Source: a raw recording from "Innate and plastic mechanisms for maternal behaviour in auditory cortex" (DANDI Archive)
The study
Mouse pups away from the nest emit ultrasonic distress calls, and virgin females can learn to retrieve them while co-housed with a mother and litter. The authors imaged calcium in excitatory or inhibitory auditory cortex neurons of female mice while playing pure tones, recorded pup calls or calls morphed in tempo, to ask how much sensitivity to pup calls is innate and how experience and oxytocin shape it.

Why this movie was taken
It is one of many recordings, not chosen for what it shows, and may be uneventful. It is a tone session from mouse EV123 (C57BL/6), a pup-experienced virgin; right auditory cortex, in vivo. Two-photon imaging of a calcium indicator (not named) in excitatory neurons; a cell brightens as calcium rises with firing. One grey panel. The clip covers 58.62 s (230 frames), an excerpt from raw frames 1145-1378 of 1450, taken at about 3.9 frames per second. A running mean of 5 frames (1.3 s) and slight spatial smoothing blur brief events; fine flicker is photon noise. Motion and bleaching are uncorrected. Tone times and scale are not recorded; the view may be rotated or mirrored.

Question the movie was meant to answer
Do excitatory neurons in the auditory cortex of a pup-experienced female change in calcium while pure tones are played, and if so which cells and when?

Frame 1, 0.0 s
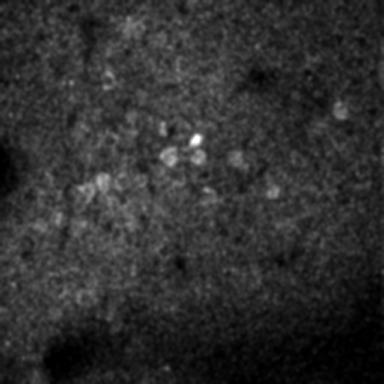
The excitatory neurons of this auditory cortex are mostly dim, with only a handful standing out, which suggests sparse activity, though one frame cannot separate firing from differences in indicator expression. Several of the brighter cells, including the pair near the centre, appear as rings because the indicator fills the cytoplasm and is largely kept out of the nucleus. The small, compact, brightest body beside that pair lacks a clear dark nucleus; it could be a very active cell, an overfilled or unhealthy one, or a soma or process caught off-centre. The diffuse haze between somata is probably neuropil, the mesh of labelled dendrites and axons, and the large dark patches are probably blood vessels or their shadows.

Sound normally reaches these neurons from the cochlea through the auditory thalamus. Spikes open voltage-gated calcium channels, so calcium jumps and then clears over hundreds of milliseconds or longer, while local inhibitory neurons restrain which cells fire. In other studies of mouse auditory cortex, tones recruit small, mixed subsets of neighbours with different frequency preferences. The session asks which cells respond in a female with pup experience. Without tone times, a later brightening will show activity but cannot by itself be assigned to sound.

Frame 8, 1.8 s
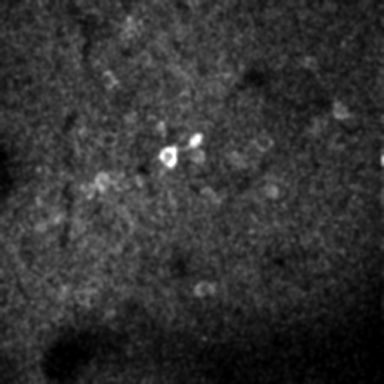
One excitatory neuron, the left member of the central pair, has just fired strongly, probably a burst. Its cytoplasm holds steady for about 1.5 s and then brightens abruptly around a dark nucleus, as expected when spikes open calcium channels. A thin process running from it toward the compact body also lights up, probably a dendrite invaded by the same calcium rise. Its partner stays dim or fades slightly, so tissue movement alone is a poor explanation.

A few scattered cells join at nearly the same time: two adjoining somata well below the pair and a faint ring to its right appear just before the jump, at about 1.5 s, and a bright spot at the field's edge appears with it. The neuropil also brightens by about 5% over much of the field from about 1.3 s, as expected if many axons and dendrites become active together; in mouse visual cortex such signals are coherent over wide areas [PMC5519560]. This points to shared input, perhaps a tone, but spontaneous cortical activity could do the same, and frame averaging blurs the order. The compact body stays bright throughout, which favours high indicator content or persistently high calcium over a brief transient.

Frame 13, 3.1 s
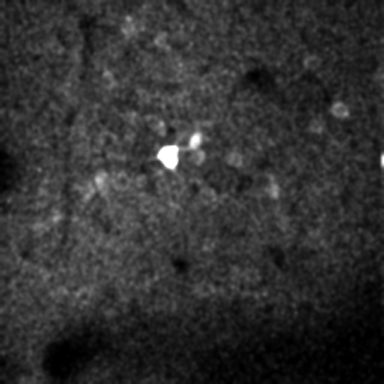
The left central neuron's calcium climbs further and then stays high, so it probably kept firing or had a calcium load too large to clear quickly. Its nucleus fills in by about 2.0-2.3 s and the soma stays saturated to the end. That hides any peak or early decay, and the filled nucleus is probably glare and display clipping rather than proof of nuclear calcium. The process toward the compact body also brightens, and a faint second one emerges on the opposite side by 2.6 s, consistent with calcium spreading through its dendrites.

The other recruited cells behave differently. The spot at the field's edge peaks at about 2.6 s at roughly three times its starting level. The ring to the right fades by about 2.8-3.1 s and the two adjoining somata below are nearly gone by 3.1 s, as expected of brief transients stretched by the frame averaging. A thin, curved neurite below and to the right of the neuron shows briefly around 2.3-2.8 s; its parent cell is unclear. The neuropil is brightest at about 2.3-2.6 s, with these cells. The quiet somata and vessel shadows hold their positions and outlines within the noise, so this looks like a short event shared by a few neurons and the surrounding neuropil rather than a change of focus.

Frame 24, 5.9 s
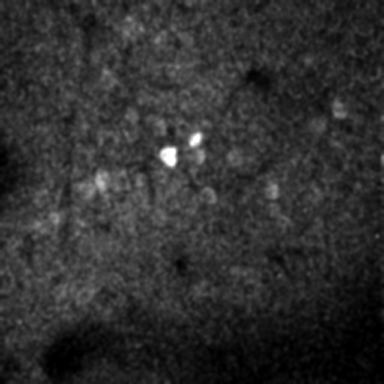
The left central neuron has probably stopped or slowed its firing and is now clearing its calcium load. Its soma stays saturated until about 5.4 s, but the saturated area shrinks gradually, and by 5.9 s faint internal texture returns, which supports the earlier view that clipping hid the nucleus. The opposite-side process fades early and the one toward the compact body is almost gone by 5.9 s. Thin dendrites have more membrane per volume, so their pumps and exchangers should clear calcium faster, although their weak signal would also vanish into the background first. The decay over seconds probably reflects a long burst and calcium binding to the indicator, rather than one brief response.

The neuropil has a second, smaller rise at about 3.5-4.4 s, when the edge spot and the process toward the compact body pause in their decline, so a second round of input may have prolonged the activity. All then fall, the neuropil to baseline by about 5 s and the edge spot to less than half its 3.1 s level by 5.9 s, while the tissue stays in place. The compact body stays bright, and no comparable new burst appears.

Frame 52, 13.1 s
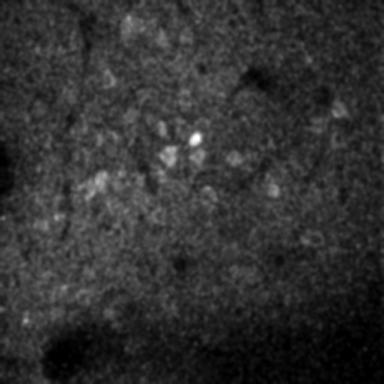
The left central neuron clears most of the calcium from its burst and settles to a lower level. The steepest visible drop comes between about 5.9 and 7.2 s, followed by a slower tail. Around 10.5-11.5 s it brightens again by roughly a tenth before falling to its lowest level so far by about 12.5 s. This could be a little renewed firing, but it is not much larger than the cell's ordinary fluctuation and nothing like the first burst. Pumps and exchangers, together with calcium unbinding from the indicator, probably account for the overall fall. A dimmer nuclear region returns by 7.2-8.2 s, which supports glare and clipping as the cause of the earlier filled look.

A small structure near the large vessel shadow at the lower left brightens from about 12.0 s and is roughly half again as bright by 13.1 s. The tissue holds still, so this is probably a small calcium rise in a dendrite or axonal swelling.

The compact body stays bright throughout, although saturation could hide modest changes. The partner and other somata vary only within the noise. If tones were played here, they drove no obvious large response in these somata.

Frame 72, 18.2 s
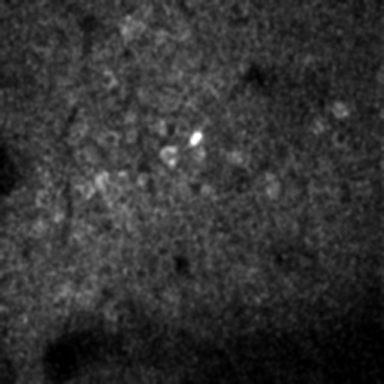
The somata of the excitatory neurons stay near baseline over these five seconds, with no transient like the earlier burst. The left central neuron holds a settled level, and the ring it shows by 18.2 s, with a brighter spot on its lower side, comes with no overall rise and no lit dendrites, so it is a resting cell.

The small structure near the lower-left vessel shadow keeps its raised signal until about 14 s and fades by about 15 s without shifting. A rise and fall over some three seconds in still tissue fits a local calcium transient, with no parent soma seen to brighten. The neuropil also rises by 2-3% around 13.3-14.0 s, close to the noise.

Small changes in the partner, the ring below it and the soma farther right are no larger than photon noise produces between averaged frames, and the same outlines persist when frames are pooled, so they indicate neither firing nor movement. The compact body stays very bright, still favouring a persistent state.

If tones continued, any somatic responses were too small, brief or sparse to stand out here. Local inhibition or mismatched frequency preference could keep these neurons quiet, but the frames cannot distinguish them.

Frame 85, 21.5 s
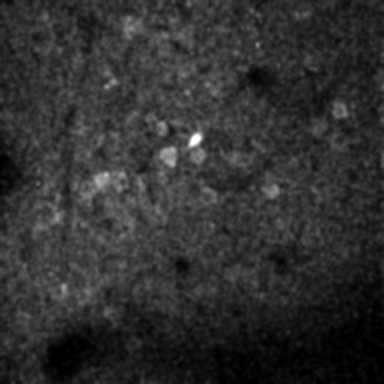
The neuropil brightens together over much of the field while most somata stay quiet. It rises about 5% at 18.4-19.5 s and is back to baseline by about 20 s. The compact body does not change with it and the somata rise less than half as much, so brighter illumination is a poor explanation, and the tissue does not move. Neuropil signal pools axons and dendrites of many neurons [PMC5519560], so this is probably a brief wave of shared, mostly subthreshold or distant input. A tone could cause it, but so could spontaneous activity or a change in arousal.

The left central neuron shows no rise with this event and stays at its resting level. The partner, the soma farther right and the soma cluster to the left of the pair vary in outline only as much as noise allows, so the modest brightening in that cluster from about 20 s is not evidence of firing.

Around 18.7-19.2 s a faint strand links the left neuron to the compact body, and a thin process extends from that body's far side. This makes it more likely to be a cell or thick neurite with processes of its own, so the link may not belong only to the left neuron's dendrite.

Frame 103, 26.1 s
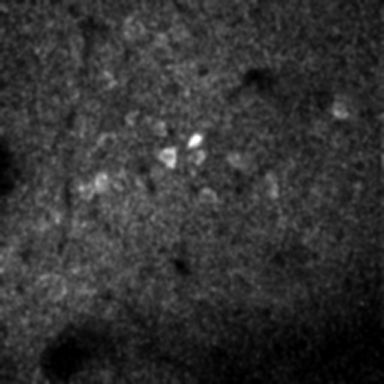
The left central neuron has probably fired again, weakly. It stays at its resting level until about 25.3 s and then brightens over less than a second, ending about a quarter brighter at 26.1 s around a still-visible nucleus. Its partner does not brighten and the tissue holds its depth and position, so movement is a poor explanation. No dendrites light up, as expected if only a few spikes were fired where the opening burst had many. The neuropil rises slightly at the same time, which would fit shared input, but that rise is close to the noise.

The other somata show no burst. The partner's crescent, the elongated soma farther right and the changing rings in the left cluster are no larger than noise between averaged frames, and pooled frames give the same outlines as before, so they do not show the tissue moving back and forth.

A thin, straight process farther left shows best at 22.3 s and fades by 23.8 s; it is too faint to interpret. The compact body stays very bright. Without tone times, the left neuron's second rise cannot be assigned to sound.

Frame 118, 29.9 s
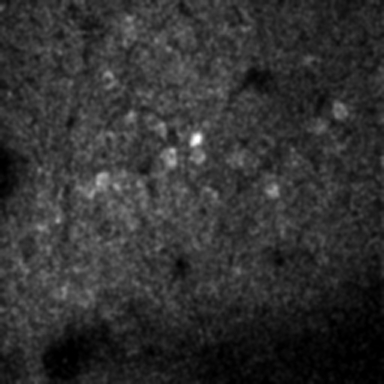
The left central neuron finishes its small second response, and the neuropil then brightens without it. The neuron stays about a quarter above rest until 26.6 s and falls back by about 27.6 s, its bright triangular outline, probably a pyramidal soma, dimming to a ring around the nucleus. A rise and fall over about two seconds in still tissue fits a brief calcium transient stretched by the frame averaging.

At 28.7-29.7 s the neuropil rises about 7% over most of the field and is back to baseline by about 30 s. The compact body does not follow and the somata rise much less, so a change in illumination is unlikely; many axons and dendrites probably became active together. The left neuron stays at rest, so this input did not drive it, perhaps because local inhibition held it below threshold or because the input was tuned to something else. The two field-wide rises, here and near 19 s, could be tone responses or spontaneous waves.

Small outline changes in the partner, the soma farther right and the cells of the left cluster are within the noise and do not show movement. The compact body stays very bright, without a transient.

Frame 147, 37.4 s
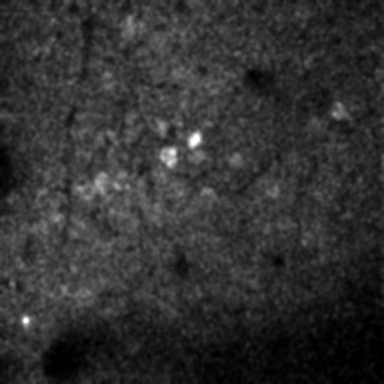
The left central neuron and a small structure near the large vessel shadow at the lower left have probably both had a calcium rise, starting together at about 36.1 s. The small structure, which also brightened at about 12-14.5 s, goes from barely visible to very bright by 37.4 s in the same place. It is about half a soma's width, so it may be a dendrite cut across, an axonal swelling or the edge of an active cell.

The left central neuron fluctuates around its resting level until 36.1 s, then brightens within a second to about 30% above it, peaking at about 37.1 s around a still-visible nucleus. This resembles its small response near 26 s, and again no dendrites light up as they did in the first burst. The tissue keeps its depth until about 37 s, so both rises begin before any movement, which makes firing the better explanation. The near-coincidence could reflect shared input, perhaps a tone, or chance.

Only in the last few frames do the partner and the soma to the lower right dim, the first sign that the plane is starting to slip. The compact body stays bright.

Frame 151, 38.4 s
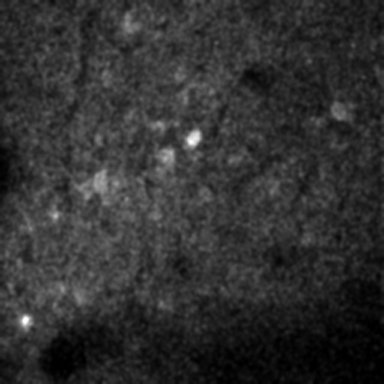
The tissue is moving to a different depth just as the left central neuron's small response is ending. The neuron fades steadily from 37.6 to 38.4 s, its ring breaking into a patchy, dimmer soma. Its partner almost disappears, the soma farther right thins out, and a thin dark vessel branch emerges beside the compact body. This many changes at once point to movement, probably a body movement of the animal. The fall therefore mixes calcium clearance with a change of slice, but the rise came while the tissue was still, so the earlier reading of modest firing stands.

The small structure near the lower-left vessel shadow behaves differently: it brightens further to a peak at about 38.1-38.4 s and broadens slightly, with a faint extension below. Because its rise also began before the movement, calcium in a dendrite or swelling is favoured, although the moving plane may now add to its brightness and shape. The compact body also stays bright.

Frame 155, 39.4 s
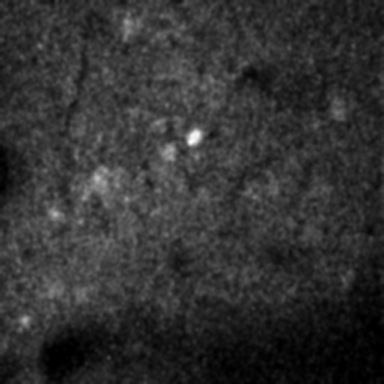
The small structure near the lower-left vessel shadow is losing its signal. It is still very bright at 38.7 s, then falls to well under half its peak rise by 39.4 s without moving sideways. A rise over about two seconds and a fall over the next one or two would fit a calcium transient, stretched by the frame averaging. Pumps and exchangers would clear a thin dendrite or axonal swelling quickly because it holds little volume per unit of membrane.

The timing of the decay alone is ambiguous, because the tissue is still moving in depth: the partner and the somata to the right stay faint or absent, the upper-right soma fades, a narrow vessel shadow sharpens, and the left central neuron shrinks to a small disc without a new burst. The rise, which began while the tissue was still, is the stronger evidence for calcium. The compact body broadens and loses its clipped core but keeps about the same total signal, as expected if a bright object is simply sampled away from its centre.

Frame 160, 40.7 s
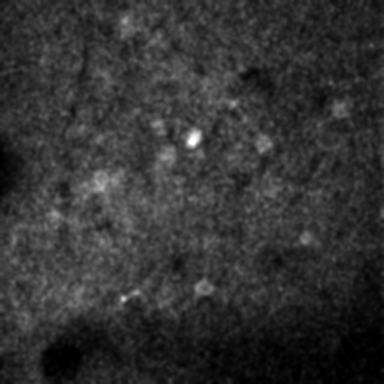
Several separate excitatory neurons have probably begun firing nearly together, and two of them sit exactly where cells joined the opening burst. A ring-shaped soma far below the central pair and a soma to the right of the compact body emerge by 40.4 s and brighten by 40.7 s; both places lit up together at 1.5-2.8 s and stayed dim in between. A smaller soma at lower right appears with them, and a beaded, curved process near the lower-left vessel shadow lights up, probably a dendrite or axon with swellings, its parent cell unseen. The repeated pairing suggests neurons that share input, perhaps a tone, though spontaneous activity could recruit the same pair.

Movement is the main rival. The tissue reaches its greatest displacement at about 39.7 s and is moving again as these cells appear, and the left central neuron becomes broader and more diffuse, so a new slice could have exposed or brightened them. The cells alone cannot separate the two readings here as they could in the still tissue of the opening burst.

The left central neuron does not join this time, and the small lower-left structure has lost most of its signal by about 40.2 s. The compact body stays bright.

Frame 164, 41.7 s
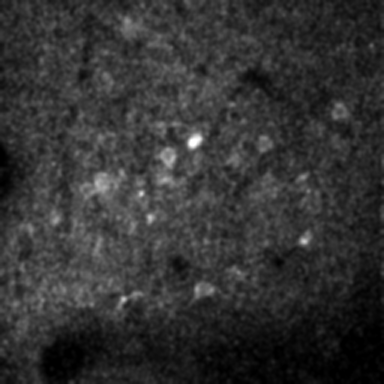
The group of cells that emerged at 40.4 s reaches its brightest, though the moving tissue still blurs firing with sampling. The soma right of the compact body peaks at about 41.0-41.2 s and dims after 41.5 s, while the soma far below and the small lower-right one peak at about 41.5 s. Such staggered peaks could be calcium transients of different sizes. The soma far below also goes from a ring to a filled, angular profile with short processes, as expected if the plane leaves its nucleus or its dendrites fill with calcium, and the curved process fades at its brightest bead.

The neuropil is about 7% above baseline at 41.0-41.5 s, most strongly around these cells in the lower and right parts of the field, which would suit shared local input. But the partner and the soma at lower right are again cut far from their usual profile by 41.7 s, so depth movement continues and could contribute to all of this. Firing remains plausible for the pair seen in the opening burst and is less certain for the others.

Two small spots below and left of the central neuron emerge from about 41.2 s and brighten. They could be active dendrites or axonal swellings, or structures entering the plane. The compact body stays bright.

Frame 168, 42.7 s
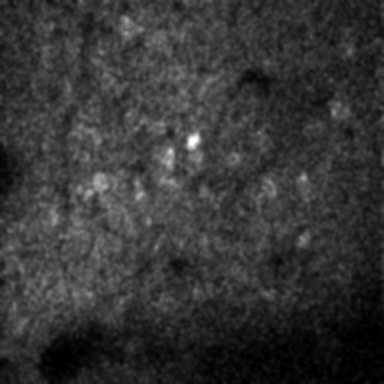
The group that emerged at 40.4 s fades while the sampling plane drifts back toward tissue seen earlier. The soma right of the compact body is nearly gone by 42.2 s, the far-lower soma and the beaded process follow by about 42.5 s, and the small lower-right cell dims but persists. Calcium clearance could produce such falls. Over the same second, however, the partner, which almost vanished at 38.4 s, returns as a faint disc and the soma farther right becomes compact again. Movement therefore shares in the fading, and modest firing in those cells remains possible.

From about 42.2 s the neuropil brightens across nearly the whole field, reaching about 10% above baseline. Many axons and dendrites becoming active with a body movement or rise in arousal would fit, although the shifting depth may contribute.

The left central neuron changes from a ring to a narrow, uneven profile, with no burst. Of the two small spots, the lower fades and the upper becomes an elongated shape after 42.2 s, as expected of a neurite cut at a new depth. Another small structure, to the right, appears as a spot at 42.0-42.5 s. The compact body stays bright, and no tone response can be identified.

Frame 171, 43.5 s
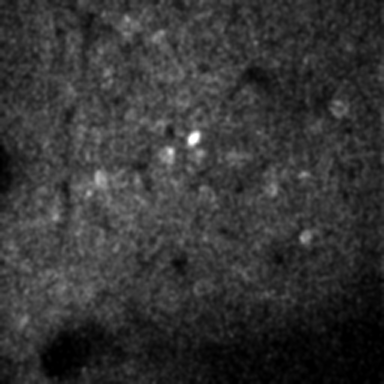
The neuropil reaches its brightest of the clip so far, about 13% above baseline at 43.0 s, and then starts to fall, while no excitatory soma shows a clear new burst. The rise is spread over almost the whole field, so it probably reflects shared activity of many axons and dendrites, perhaps with movement or arousal, although the changing depth may add to it.

The tissue is still shifting but is settling back. The compact body, the lower-right cell and the vessel shadows move slightly the same way, direct support for movement, and the somata near the centre regain most of their usual profile by about 43.3 s. The left central neuron goes from a narrow, uneven strip to a rounder soma with a slightly darker interior, and the upper-right soma becomes a clear ring.

The small lower-right cell tightens into a small, round profile with a brighter rim by 43.5 s, so its persistence now looks more like a resting soma brought into the plane than continued firing. The elongated spot below and left of the central neuron and the short process beneath that neuron fade by about 43.3 s, probably neurites leaving the plane, although calcium clearance could contribute. The compact body stays very bright, and no tone response can be identified.

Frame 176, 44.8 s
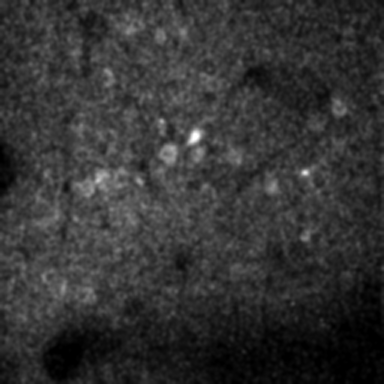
The tissue has nearly returned to its usual depth, and the excitatory neurons show no clear new burst. From about 44.0 s the somata near the centre have the profiles they had before the disturbance, although the whole field still sits slightly to one side. The left central neuron shows a ring around its nucleus, without lit dendrites, and the small lower-right cell fades to a faint remnant, supporting its reading as a resting soma crossing the plane.

The compact body's bright core narrows and tapers toward the left neuron, probably a soma or thick neurite cut where a process leaves it.

One small structure to the right tightens from a faint arc into a bright point, climbing between about 43.5 and 44.8 s. Much of this rise comes while the neighbouring somata hold their profiles, so a calcium rise in a dendrite or axonal swelling is now the better guess, though a small remaining tilt of the tissue could also bring it into view. The neuropil stays several percent above baseline, so the raised background activity that came with the movement has not ended.

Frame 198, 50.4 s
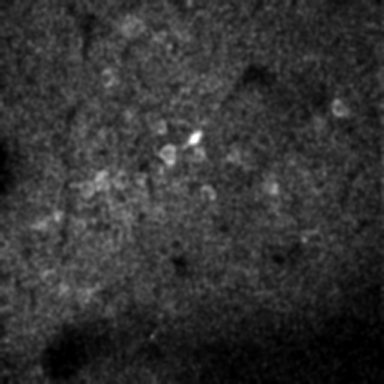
The excitatory neurons show no clear somatic burst, but a small neurite to the right probably had a brief calcium rise. The bright point there peaks at about 45.8 s, stretches into a short streak with a thin process by 46.6 s, has lost about half its peak by 47.6 s and levels off faintly by about 48.4 s. The neighbouring somata keep their profiles throughout, so clearance from a thin dendrite or axon explains the fall better than movement. Because the field is still displaced slightly sideways, and the structure stays fainter but visible, a neurite running obliquely through a tilted plane is not excluded.

The neuropil stays about 5% above baseline until about 50 s, long after the larger rise at 43 s, as might follow a lasting change in arousal or simply from the displaced tissue.

The left central neuron keeps its dark nucleus and an angular outline, again suggesting a pyramidal soma at rest. Changes in the ring below the partner and in the left cluster are about as large as the noise. The compact body stays bright, and a faint process again points from it toward the left neuron. No tone response can be identified.

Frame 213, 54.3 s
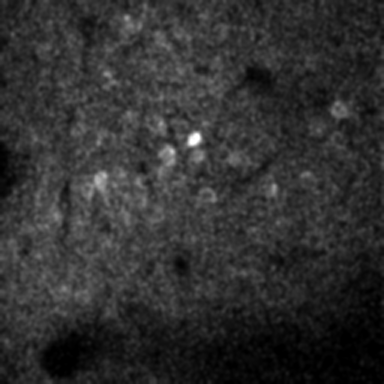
The excitatory neurons again show no clear burst, and the tissue is settling back into the position it held before the disturbance. The slight sideways displacement left from the movement disappears between about 50 and 54 s, and the neuropil falls from about 4% above baseline to baseline over the same time. Whatever raised the background, whether ongoing input, arousal or the displacement itself, has ended.

The somata near the centre keep their usual depth. The left central neuron shows an angular ring until about 51.7 s and a more evenly filled soma by 53.0 s, without lit dendrites and with no overall rise, so it is a resting cell seen through noise. The partner and the arc-shaped cell below it vary in the same minor way.

The left cluster's lower-left neighbour brightens on one side at 51.2-51.7 s and falls by 52.2 s. A small, brief calcium rise is possible, but it is not far outside the noise. The compact body loses its taper and rounds up while staying very bright, as the process leaves the plane with the returning tissue. No tone response can be identified.

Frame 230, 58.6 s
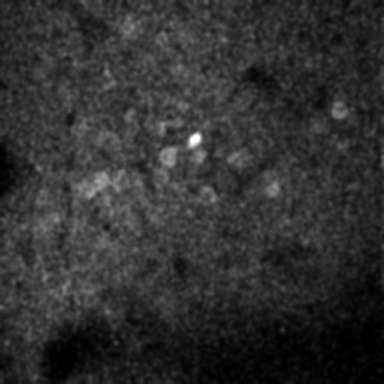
The excitatory neurons end the clip without a clear burst, in tissue that is now still. The left central neuron stays at its resting level with no abrupt rise or lit dendrites, and its changes between filled and ringed, like those in the left cluster, are no larger than noise between averaged frames. The neuropil also stays at baseline, so no further field-wide event occurs.

To the right, a faint arc tightens into a bright point around 56.3-56.8 s and is gone by 57.9 s. This seems to be the same structure that was bright at 44.8-47.6 s. The somata hold their depth and position here, so a second small calcium rise in a dendrite or axonal swelling is more likely than movement, although the point is too small to be sure.

The compact body never shows a clear transient, so persistent high calcium or indicator content remains likeliest. The opening burst is by far the largest somatic event, and the left central neuron's smaller rises near 26 and 37 s are its only other probable firing. Without tone times, none can be called a sound response.

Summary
In auditory cortex, sound-driven input from the thalamus and local inhibition together determine which excitatory neurons fire. Spikes admit calcium, which pumps and exchangers then clear. Here somatic activity was sparse. The left central neuron brightened abruptly by 1.8 s and lit thin processes, probably dendrites. It stayed saturated until about 5.4 s and lost most of its signal by about 8 s, consistent with a long burst. Two adjoining somata far below it, a soma to the right and a cell at the field's edge brightened with it, and the neuropil rose over the field. The left neuron had two smaller rises, of about a quarter at 25.6-27.4 s and about 30% at 36.1-38 s. The neuropil rose again by about 5% at 18.4-19.5 s and 7% at 28.7-29.7 s with little somatic response.

The tissue was still until about 37 s. It then moved in depth, most at about 38-43 s, regained its usual depth by about 44 s and its position by about 54 s. A small structure near the lower-left vessel brightened at 12-14.5 s and, more strongly, at 36.1-39.7 s. During the movement several cells emerged at 40.4-41.7 s, two of them at the sites active in the opening burst, and the neuropil peaked about 13% above baseline at 43 s.

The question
The movie answers this only partly. Excitatory neurons do change in calcium during this tone session. The left central neuron did so convincingly once (by 1.8 s, saturated to about 5.4 s) and modestly near 26 and 37 s, while its partner did not brighten. The two adjoining somata below, the ring to the right and the edge cell responded at 1.5-3 s, or to about 6 s for the edge cell, in still tissue, so these are probable transients too. The reappearance of the same two soma sites at 40.4-41.7 s suggests repeated co-activation, but movement leaves it uncertain. Field-wide neuropil rises at about 2, 19 and 29 s show shared input without matching somatic firing. Without tone times, none of these events can be tied to sound; spontaneous activity or arousal would serve as well. The quiet of the other somata does not show unresponsiveness, because averaging and noise could hide small responses. Nothing here addresses the effect of pup experience.

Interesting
1. The compact body stays very bright from 0.0 to 58.6 s, lacks a clear nucleus, sometimes shows a process and does not follow the left neuron's activity. It could be an overfilled or unhealthy cell with persistently high calcium, or a thick neurite. That it is persistent is fairly certain; its identity is not. A depth stack, a calcium-independent marker and a later imaging session would help.

2. The small structure beside the lower-left vessel brightened twice, both times starting in still tissue, and no parent soma visibly lit up. A calcium rise in a dendrite or axonal swelling is likely; which of the two it is remains unknown. Its second rise began with the left central neuron's at 36.1 s, which may be shared input or chance. Fast multi-plane imaging would show what it belongs to.

3. The neuropil rose over the whole field several times, and most strongly with the movement at 38-43 s. In mouse visual cortex, neuropil signals pool many processes and are coherent over wide areas [PMC5519560]. In mouse auditory cortex, brief whisker and body twitches, spontaneous or triggered by tones, accompany changes in neural activity [PMC13326863], and locomotion weakens sound responses on average [PMC10499203]. A body movement or arousal change here is a guess. Synchronised sound times, body video and pupil recording could separate tone responses from behaviour.

